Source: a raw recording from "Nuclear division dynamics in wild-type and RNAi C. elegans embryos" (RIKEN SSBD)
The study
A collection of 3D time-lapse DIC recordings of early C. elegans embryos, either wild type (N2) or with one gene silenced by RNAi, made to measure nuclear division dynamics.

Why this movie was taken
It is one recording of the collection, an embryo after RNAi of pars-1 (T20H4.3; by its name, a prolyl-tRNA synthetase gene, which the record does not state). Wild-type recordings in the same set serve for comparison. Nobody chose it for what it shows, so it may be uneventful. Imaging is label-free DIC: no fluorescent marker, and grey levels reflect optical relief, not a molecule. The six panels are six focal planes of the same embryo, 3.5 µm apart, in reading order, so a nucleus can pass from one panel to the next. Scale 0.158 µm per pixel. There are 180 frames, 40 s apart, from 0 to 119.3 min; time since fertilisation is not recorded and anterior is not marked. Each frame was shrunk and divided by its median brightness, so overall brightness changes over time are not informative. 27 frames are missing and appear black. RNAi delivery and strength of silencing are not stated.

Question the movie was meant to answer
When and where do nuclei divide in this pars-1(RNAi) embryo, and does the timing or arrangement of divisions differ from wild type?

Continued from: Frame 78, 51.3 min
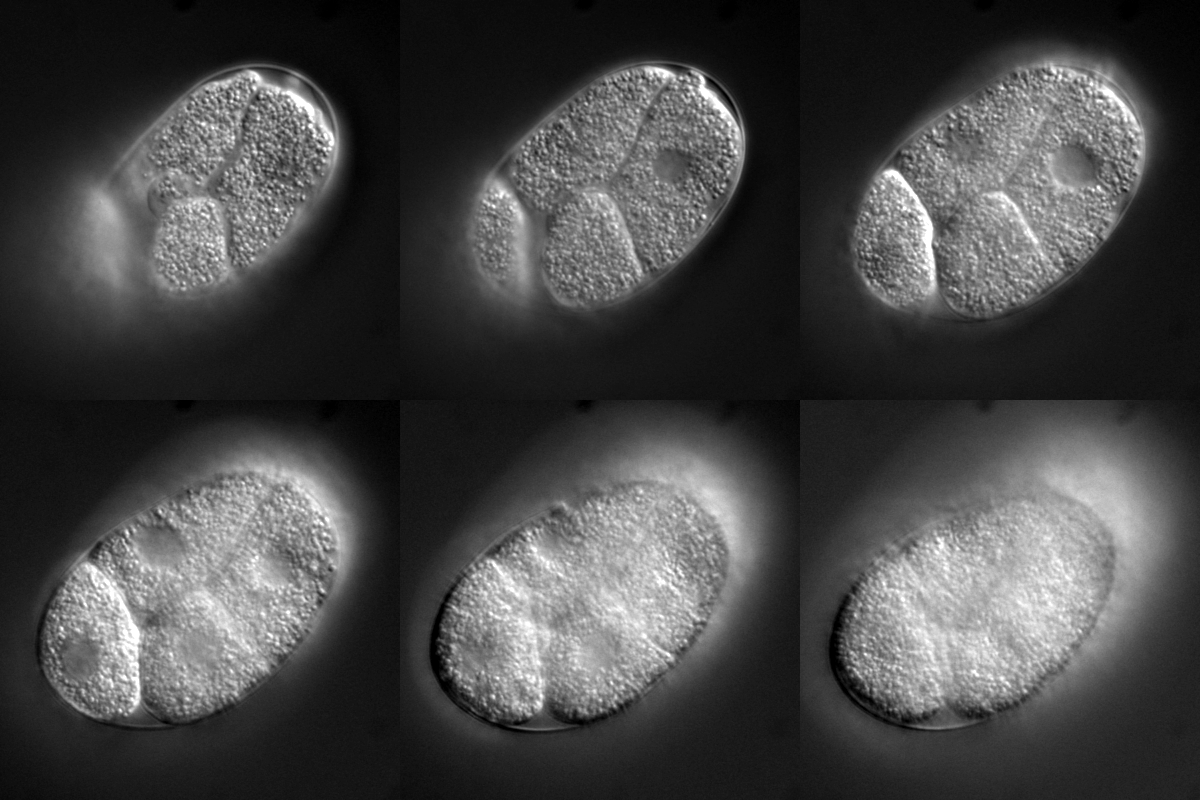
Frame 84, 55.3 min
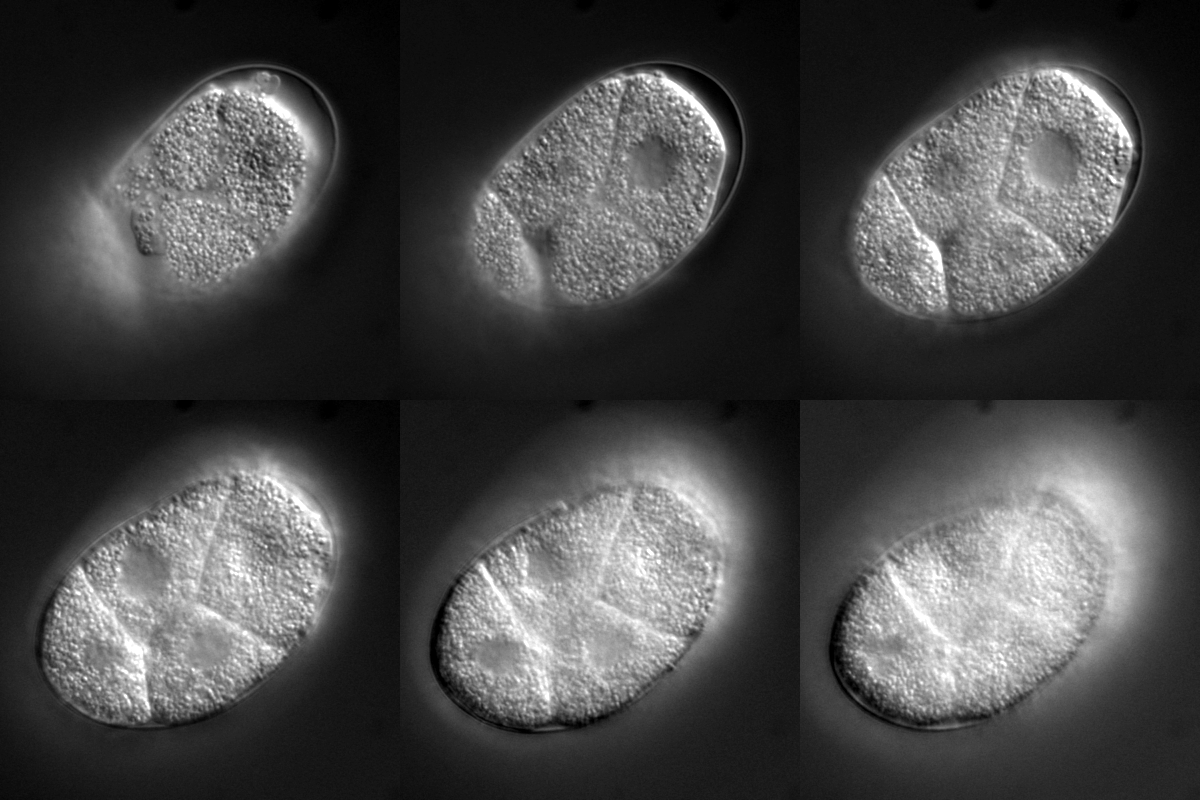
The embryo remains in four-cell interphase, with its cells packing more closely as their nuclei grow. EMS loses its narrow dome and spreads anteriorly along the shell, pushing back ABa's ventral edge. The ABa–ABp contact turns more transverse, and P2's contact with its neighbours straightens into a nearly continuous line in deeper planes. Low cortical tension and adhesion probably let these contacts lengthen within the shell, although slight rolling of the embryo could contribute. P2 still touches ABp, preserving the contact needed for Notch signalling in wild type.

ABa's nucleus enlarges steadily, as continued nuclear import would produce, while P2's and EMS's become clearer in deeper planes. By 55.3 min ABa has drawn away from the anterior shell, its free surface flattened into facets; this may be early premitotic tension or simply repacking.

About 13 minutes after AB's furrow, no nucleus has broken down. In two wild-type recordings of this set ABa's nucleus breaks down about 12 minutes after AB's furrow, so this interphase is beginning to run long as well.

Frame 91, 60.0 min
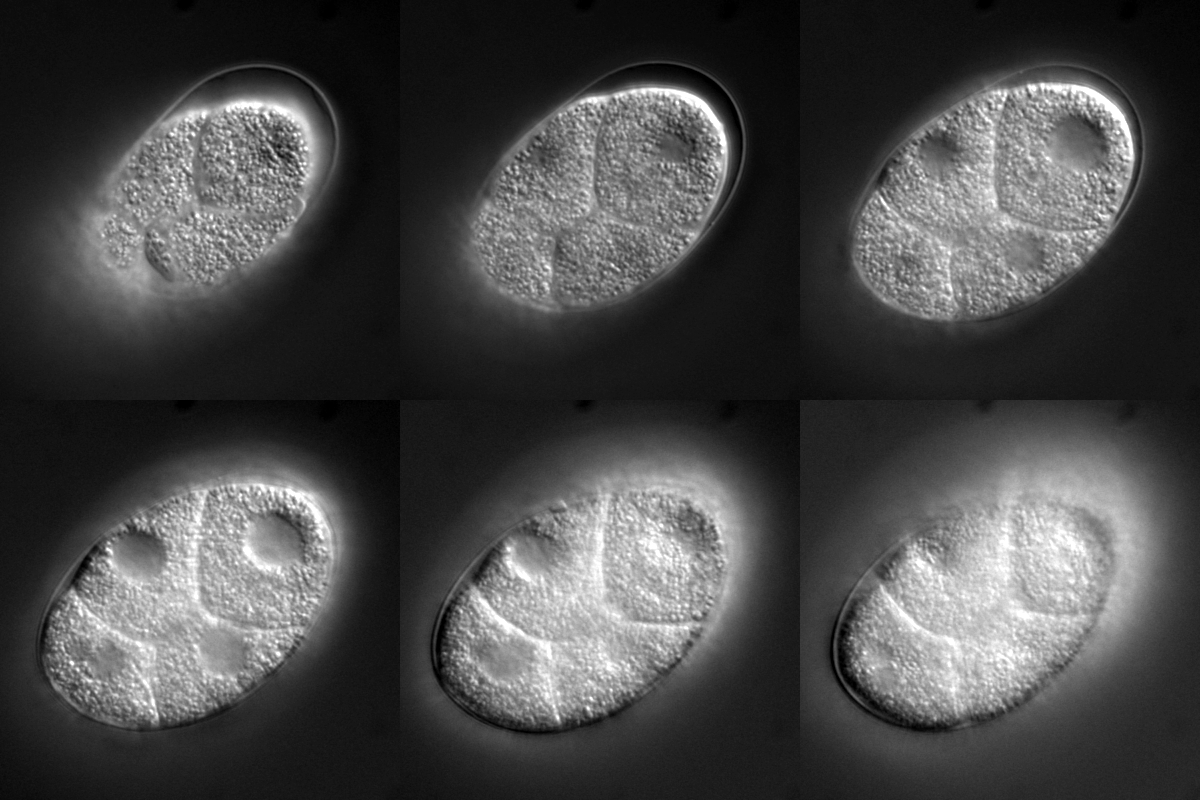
The embryo is still in four-cell interphase, but ABa and ABp look close to mitosis. Their nuclei have become large, sharply bounded discs that lie off-centre, ABa's toward its anterior outer surface and ABp's against its outer flank. Both are also clearer in deeper planes, so they have moved as well as come into focus. Microtubule pulling on their centrosomes is a probable cause, though reshaping of the cells could carry the nuclei too.

ABa loses its facets and becomes smoothly domed. By 58.7 min it bulges into ABp and EMS, and the ABp contact straightens again by 60.0 min, so its tension may have risen only briefly. The once nearly straight front between P2 and its neighbours now bends where ABp, EMS and P2 meet, while P2 keeps its contact with ABp.

EMS's and P2's nuclei remain intact and smaller. About 18 minutes after AB's furrow no envelope has broken down, against about 12 in the wild-type recordings. This second cycle is clearly slower than theirs, whatever part an unrecorded temperature difference plays.

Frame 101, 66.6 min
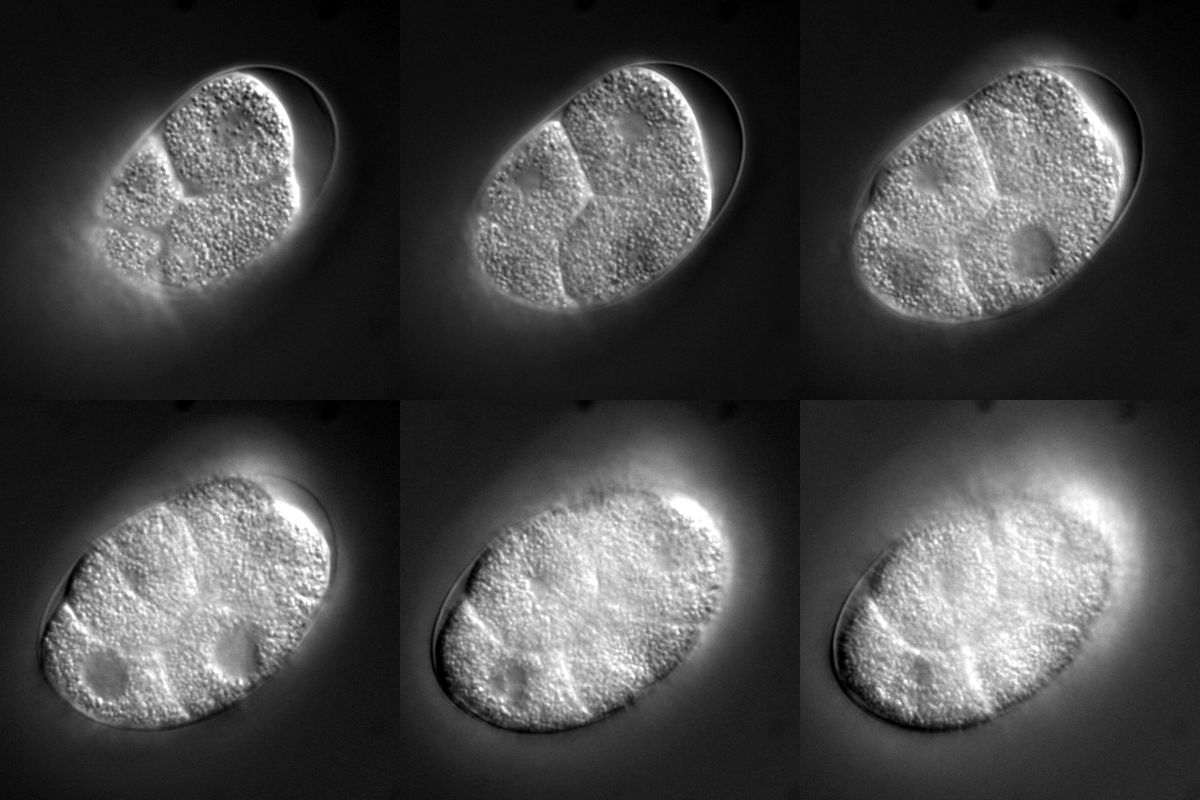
ABa and ABp have entered mitosis, ABa slightly first, while EMS and P2 remain in interphase. ABa's nucleus is still a sharp disc at 62.0 min, blurs and shrinks by 63.3 and leaves only small smooth patches by 65.3, so its envelope probably broke down near 63 min. ABp's nucleus follows by one to two minutes.

By 66.6 min ABa has abruptly stretched and its free anterior face has flattened away from the shell, as AB's did at probable anaphase. A smooth patch lies in a shallow plane and a fainter one deeper toward EMS, so its spindle probably tilts through depth; in wild type both AB daughters divide roughly left–right. No complete furrow is visible.

EMS's nucleus has grown large and sharp, and P2's is also intact, preserving the AB-first order. About 25 minutes separate AB's breakdown from ABa's, against 13–15 in four wild-type recordings of this set, whereas mitosis is only slightly longer than theirs. In wild type the fraction of the first cycle spent in mitosis does not change with temperature [PMC4415524]. Lengthened interphase therefore fits better than simple cooling, although matched controls are needed.

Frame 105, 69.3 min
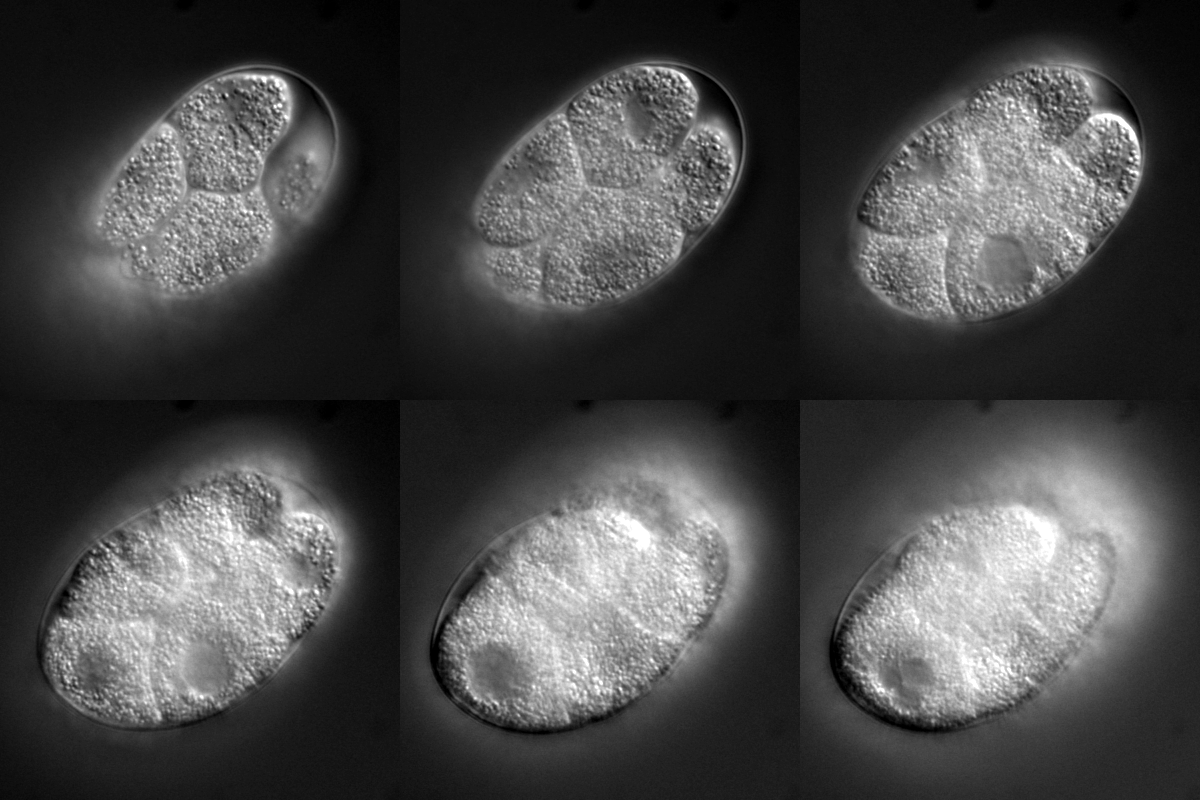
ABa has entered cytokinesis while ABp is still finishing mitosis. ABa's free anterior face notches at 67.3 min, about four minutes after its probable envelope breakdown. By 69.3 min a deep cleft separates a daughter that reaches into the shallow planes from one that extends deeper and rounds up beside EMS, into the space ABa had left under the anterior shell. This supports a spindle tilted through depth. Their inner separation is not clear in every plane. A smooth patch in the shallow daughter is probably its re-forming nucleus or centrosomal region.

ABp lengthens posteriorly over P2, bending their contact, and its deep surface domes up. Its poles are probably separating in anaphase, partly through depth, but I see no convincing furrow, so ABp still trails ABa.

EMS and P2 keep large, intact nuclei. EMS's shifts toward the P2 contact, while P2's enlarges in deeper planes. In wild type P2 signals orient EMS's spindle, but displacement by the reshaping neighbours would also explain this shift.

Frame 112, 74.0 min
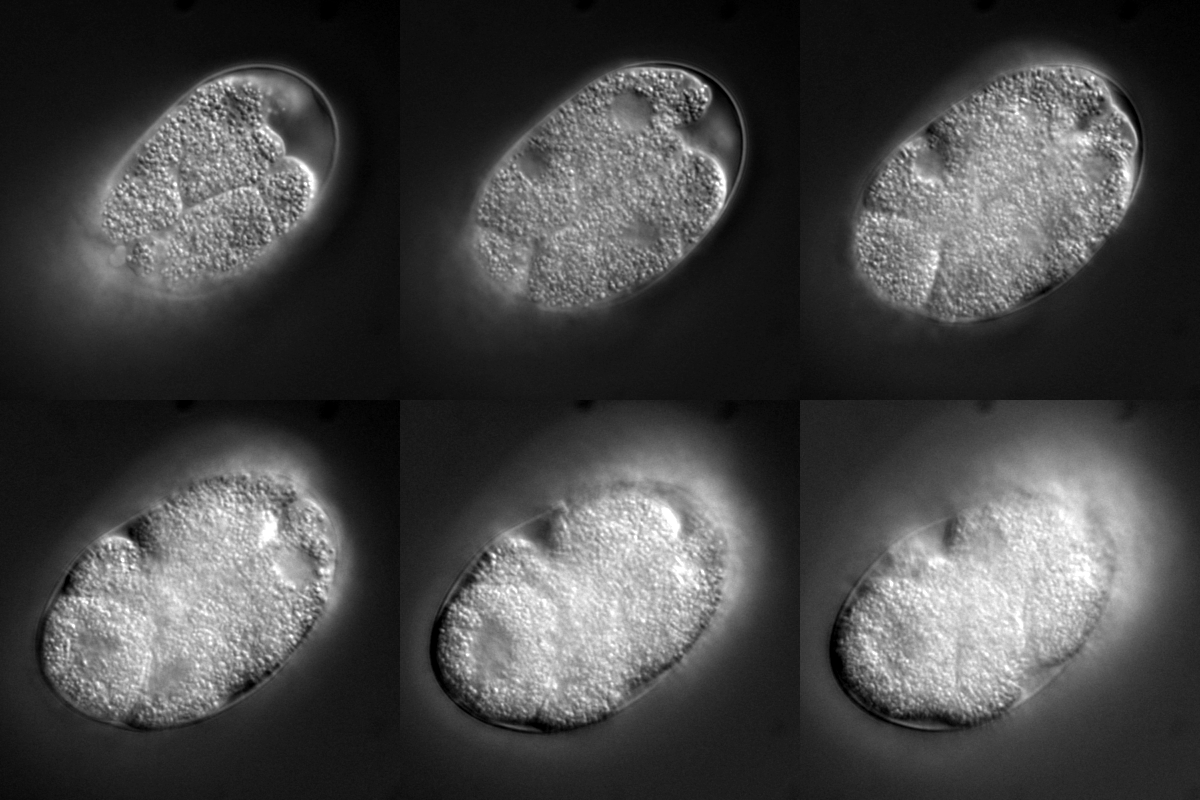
ABp has begun cytokinesis and EMS has entered mitosis, while P2 still holds its nucleus. ABp's surface becomes irregular at 70.6 min; by 72.7 min a notch separates its deep domed part from the part over P2, and it deepens by 74.0. It follows ABa's furrow by about three to five minutes, though their separation inside is not resolved.

Re-forming nuclei appear near that cleft and in ABa's daughters. ABa's deeper daughter, now spreading beside EMS, shows a growing smooth disc by 74.0 min. Its shallower sister extends irregular lobes at the free surface, perhaps blebs from a still contractile cortex.

EMS's nucleus is distinct at 70.6 min, shrinks by 72.0 and is no longer a clear disc by 73.3, so its envelope probably broke down near 72 min. P2's nucleus is less sharply outlined by 74.0 min but remains a large smooth area. The order AB daughters, then EMS, with P2 still waiting, matches wild type. EMS's lag of roughly nine minutes behind ABa is far longer than the two to three minutes in two wild-type recordings of this set. The lineages have thus drifted apart by more than the general slowing of the cycle would explain.

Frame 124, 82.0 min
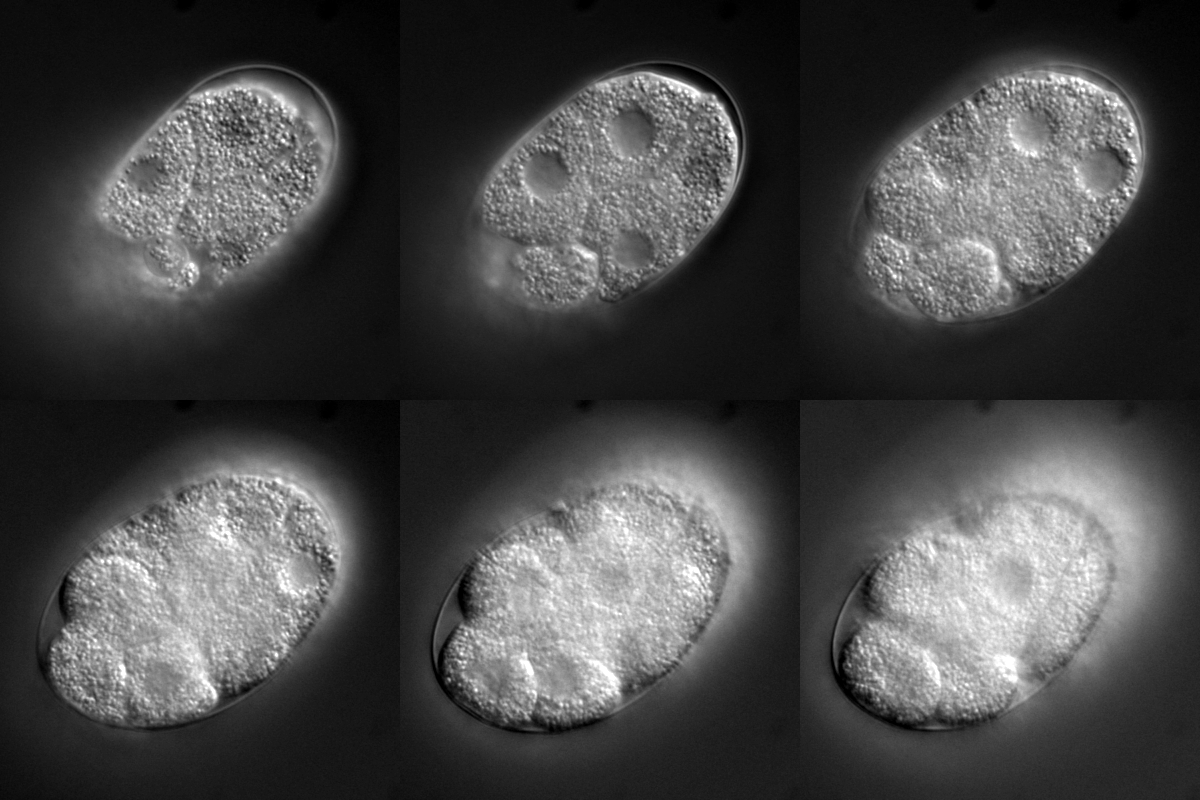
EMS and P2 have divided in turn, so the embryo has probably reached eight cells with wild-type neighbours. EMS's furrow is already deep by 76.0 min, within about four minutes of envelope breakdown. It leaves E against P2 and MS toward the anterior, and both rebuild nuclei. In wild type, a Wnt signal from P2 makes these daughters unlike.

P2 rounds up but keeps a shrinking nuclear disc until 78.0 min, loses it by about 79–80 min, and elongates. At 82.0 min a cleft from the free posterior face separates probable P3, beside E, from probable C, next to ABp's daughters, although inner separation is uncertain. P2 follows EMS by about six minutes, somewhat more than the roughly four minutes in two wild-type recordings of this set, but its mitosis takes only about four minutes.

The four AB granddaughters enlarge their nuclei, including one now visible in the deepest plane, and have reached interphase. ABa's shallower daughter loses its lobes and fills the anterior gap, probably as cortical contractility falls.

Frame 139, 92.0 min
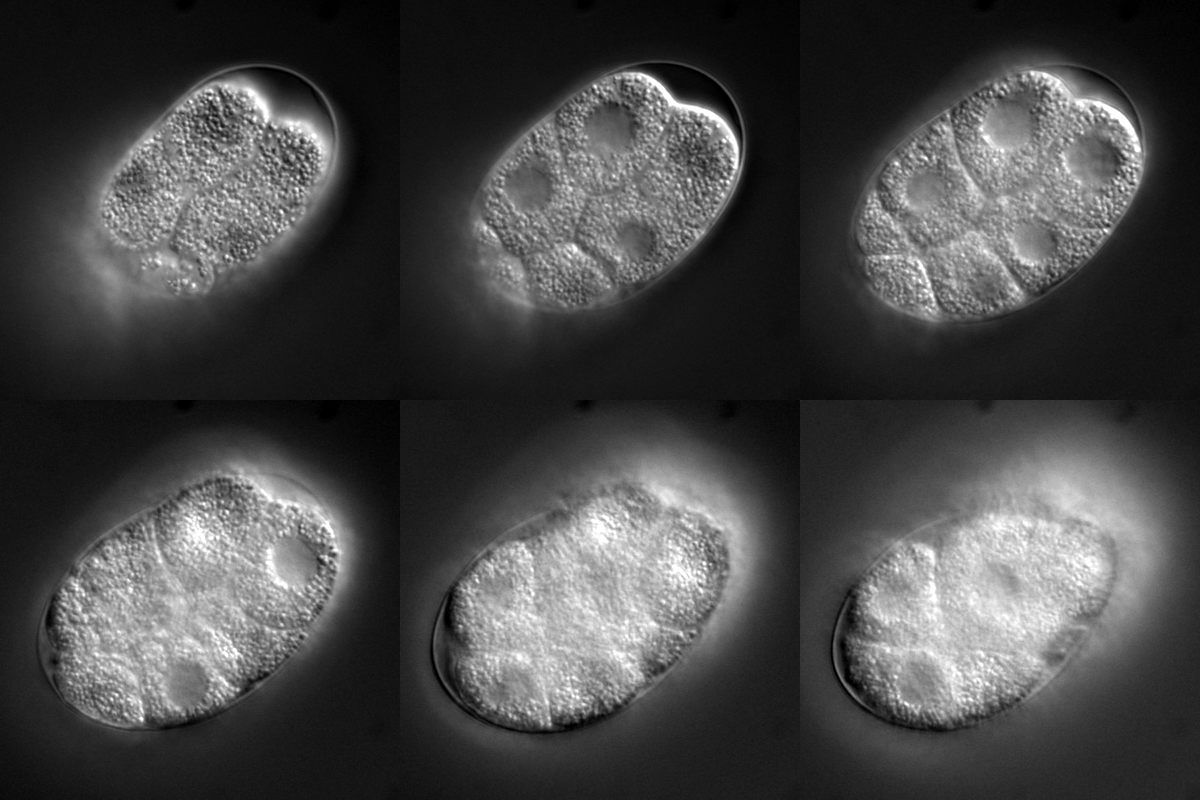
All eight cells are now in interphase, settling P2's uncertain division. C and P3 stay rounded until about 85 min, then flatten together from 86.6 min and fill the posterior cleft, as relaxing postmitotic cortices allow. By 92.0 min a continuous boundary separates them in the deepest plane. C's nucleus appears as a small patch around 85 min and enlarges; P3's is visible by about 86–87 min and is a clear disc by 90. Internal contacts elsewhere straighten.

At the anterior end the opposite happens: from 87–88 min a cleft deepens between two AB granddaughters, probably ABa's daughters. Each side keeps its own large, intact nucleus, so this is a separation between existing cells, not a furrow. Both domes smooth and pull away from the shell, perhaps early premitotic rounding.

About 29 minutes after ABa's breakdown, no AB granddaughter has visibly entered mitosis. This cycle already exceeds the previous 25 minutes, and two wild-type recordings of this set complete the same cycle in about 14. That adds to the evidence for prolonged interphase, although temperature-matched controls remain essential. Cell arrangement still looks close to wild type.

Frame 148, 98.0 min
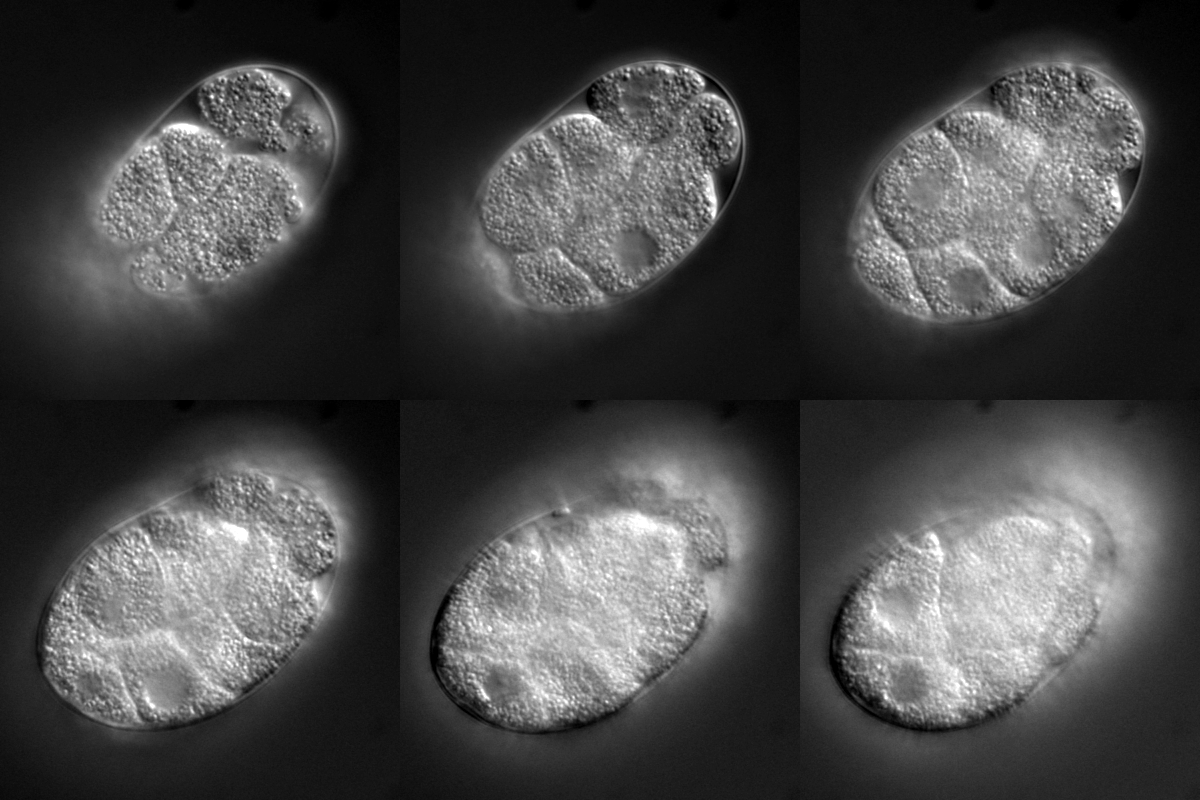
The AB granddaughters have entered mitosis in pairs, and probable ABa's two daughters are already in cytokinesis. The more dorsal one loses its clear nuclear disc at about 93–94 min; its sister's blurs by 94.0 min and is gone by 96.0. This supports reading the earlier anterior cleft as premitotic rounding. About four minutes after breakdown, both cells furrow: by 97.3 min notches cut the flanks, and by 98.0 min deep clefts set anterior daughters, pushed into the space beneath the shell, apart from more posterior ones. The division axes are thus largely anteroposterior, as in wild type, although inner separation is unresolved.

Probable ABp's daughters trail by about three to four minutes: the deepest nucleus fades by 96.7 min, and the other becomes irregular at 97.3 min and disappears by 98.0. MS, E, C and P3 keep intact nuclei, preserving AB-first order.

Breakdown-to-breakdown time in this lineage is now about 30 minutes, up from 25 and about twice the wild-type recordings, yet mitosis still takes only about four minutes. Interphase is therefore absorbing most of the extra time, consistent with limited protein synthesis but unproven without matched controls.

